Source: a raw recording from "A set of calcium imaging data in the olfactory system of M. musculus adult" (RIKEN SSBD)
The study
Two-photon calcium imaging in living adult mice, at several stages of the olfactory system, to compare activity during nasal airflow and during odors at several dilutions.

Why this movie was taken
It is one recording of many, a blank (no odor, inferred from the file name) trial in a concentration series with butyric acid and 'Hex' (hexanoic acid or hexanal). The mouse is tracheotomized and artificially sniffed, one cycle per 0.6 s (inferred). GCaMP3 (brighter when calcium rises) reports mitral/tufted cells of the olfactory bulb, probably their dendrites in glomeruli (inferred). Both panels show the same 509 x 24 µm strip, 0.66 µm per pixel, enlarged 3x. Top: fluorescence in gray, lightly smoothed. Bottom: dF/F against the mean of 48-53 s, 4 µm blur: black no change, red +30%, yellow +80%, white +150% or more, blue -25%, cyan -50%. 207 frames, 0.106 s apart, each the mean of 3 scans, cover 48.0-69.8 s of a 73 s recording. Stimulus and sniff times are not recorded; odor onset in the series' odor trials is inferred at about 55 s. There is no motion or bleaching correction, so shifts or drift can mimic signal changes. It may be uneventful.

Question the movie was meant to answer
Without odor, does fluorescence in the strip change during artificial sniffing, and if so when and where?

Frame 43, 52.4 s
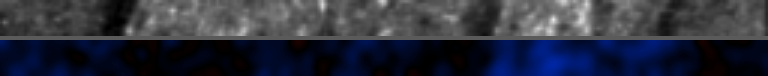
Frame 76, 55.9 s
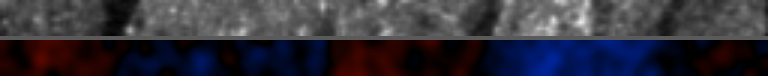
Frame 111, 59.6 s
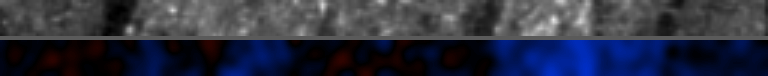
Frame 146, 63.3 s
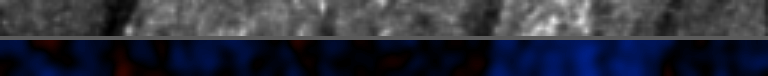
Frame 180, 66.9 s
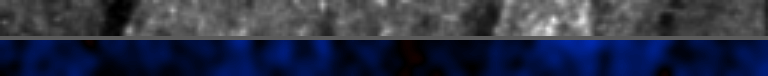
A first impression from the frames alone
A blank trial carries a five-second shift of opposite sign in neighbouring glomeruli, near the time odor would arrive. At 55.9-56.0 s the wide domain's nearer part and the far-end neuropil are above their mean while the domains on either side fall. The border at the narrow seam in the wide domain stays sharp through about 60.4 s. Uniform bleaching or a global state change would not give both signs. Weak excitation (trace odor or a valve-related flow change) with lateral inhibition is a plausible inference. If so, the 'no odor' control is not neutral, and weak odor responses should be measured against it. A single trial cannot exclude chance.

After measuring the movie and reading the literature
A "no odor" trial still changes glomeruli oppositely
In a single mouse recording labelled as having no odor, some neighbouring smell-processing regions dimmed by about 10% and others brightened by about 5% for roughly six seconds, starting near the time odor arrives in other trials, but one recording cannot show why.

The tests that would settle the cause could not be run: no second blank, valve record, flow trace or odor sensor exists here. What follows rests on 1 of 1 blank trials and six domains in one strip.

Seen: the bulb does not stay at rest in this blank. From about 55.2 s, part of the wide domain, the brightest domain and its adjoining neuropil fall about 10%; the other part of the wide domain and the far-left neuropil rise about 5%. The boundary lies near the seam of the wide domain. In 9 of 9 sniffs of the event both parts of the wide domain show the opposite signs, against 0 of 50 baseline sniffs in five movies, at thresholds chosen afterwards. The best joint fit is 55.2-60.9 s, and the falling part then overshoots by 8-11%. The observation is confirmed.

Processing did not create it. Both half strips, odd and even frames, per-sniff means and the separate dF/F panel agree. Lateral shift is at most 0.07 µm until 60.1 s, then up to 0.17 µm. Fine contrast in the dimming wide part falls 7.5%, so a small axial movement is unlikely, not excluded.

Inferred: the blank stream was switched and acted as a stimulus. The odor trials begin at 54.9-55.3 s in 4 of 4 movies. Against this, domains start at different times (55.2-56.9 s), the end comes before the Hex offset, the bright domain drifts down again later, and baselines are short. One baseline sniff elsewhere reaches half the event's contrast.

Untested: what the stream delivered. The blank map resembles butyric acid (r = 0.73-0.82) and not Hex, but over six domains p = 0.058, the match weakens when sniff modulation is held constant, within-domain structure does not support it, and the falling wide part is excited in 4 of 4 odor trials. Alternatively, changed airflow or background odor removes sniff drive: the strongly sniff-modulated domains fall most (r = -0.79). That does not explain the two rising domains. Lateral inhibition, the first reader's mechanism, was not tested; an opened study found suppressive mitral/tufted signals usually accompany reduced glutamate input (PMC8059884).

The nearest opened paper, PMC6597857, reports excitation and suppression by clean-air inhalation in single cells. What is left as new is a seconds-long, opposite-sign glomerular shift in one blank. The likely source paper (Iwata et al. 2017, inferred) could not be read and may show it.

For this trial, weak odor effects of 5-10% should be judged against time-matched blanks, not only the pre-stimulus period.

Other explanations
1. Spontaneous or state fluctuation, about 12%. For: one trial; staggered onsets; slow later drift in bright; only about 6 s of baseline per movie, so rare events cannot be excluded; one Hex900 baseline sniff reaches a 0.097 contrast. Against: start near odor onset; 0 of 50 baseline sniffs with the pattern; event contrast twice that largest single sniff and four times the 2-s baseline means.
2. Motion or focus shift, about 2%. For: fine-structure match falls slightly in the window (wideA 0.993 to 0.982) and wideA fine contrast falls 7.5% (0.925); lateral shift grows to 0.25 px after 60.7 s. Against: the shift is small during most of the event; matches in late frames are similarly lower without the pattern; contrast of fine structure in bright hardly changes (0.98) though it dims 10%. Axial movement is not measured directly.
3. Bleaching, laser drift or detector offset, about 1%. Against: opposite signs, recovery; a vessel region changes by only 0.0016 units against -0.035 in wideA. Hemodynamics unlikely for the same reason but no red reference exists.
4. Sniff aliasing, averaging or display: rejected as cause. It survives per-sniff means, template subtraction, upper and lower half strips, odd and even frames, and shows in the separate dF/F panel.
5. Mislabelled weak odor trial: cannot be excluded; the label is from a file name.

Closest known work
Nearest, PMC6597857 (opened at passages): artificial inhalation; clean air excites 9.5% of superficial tufted cells (22/231) and suppresses 21 of 231 tufted and 2 of 89 mitral cells; raises cleaned versus room air and incomplete odor clearance. Same: inhalation without odor gives both signs in bulb output. Left as new: a seconds-long glomerular shift with both signs in one blank trial.
PMC8059884 (opened): suppressive M/T calcium signals nearly always accompany reduced glutamate input; little evidence for lateral inhibition. Differs: odor trials.
PMC11908152 (opened): more excitation drives more suppression in subsets of M/T glomeruli. Differs: odor, awake.
PMC3610170 (opened): sniff-locked M/T signal in clean air, higher in sniff bursts. Differs: global, one sign.
PMC4219419 (opened): pure mineral-oil trials set the response null. PMC9352350 (opened): blank and solvent controls, washing against contamination. Neither retrieved passage describes such a blank response.
PMC3027679 (abstract only): nasal flow rate reshapes bulbar odor responses.

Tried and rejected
- Correlation with baseline brightness: r = -0.60, weaker than with sniff modulation (-0.78), a check.
- Butyric resemblance as proof of trace odor: rejected (p = 0.058 over six domains; partial r 0.40-0.57; within-domain r from -0.39 to 0.65; baseline maps up to 0.68 by chance).
- Within-domain structure of bright matches Hex (0.72, 0.60) and not butyric (0.03, -0.32), a check: against the butyric reading.
- Sniff-phase-resolved differences did not separate trace odor from flow change.
- A common onset in all domains: not found. farR's own best box is the 61.7-63.7 s overshoot, not the event.
- Vessel-edge change near columns 105-140 at 62-64 s is probably the 0.25-px shift; excluded.
- The earlier draft gave 0.1 px as 0.02 µm and as valid for the whole event; corrected to 0.07 µm, until 60.1 s.
- First onset script failed on syntax, rerun as a check.

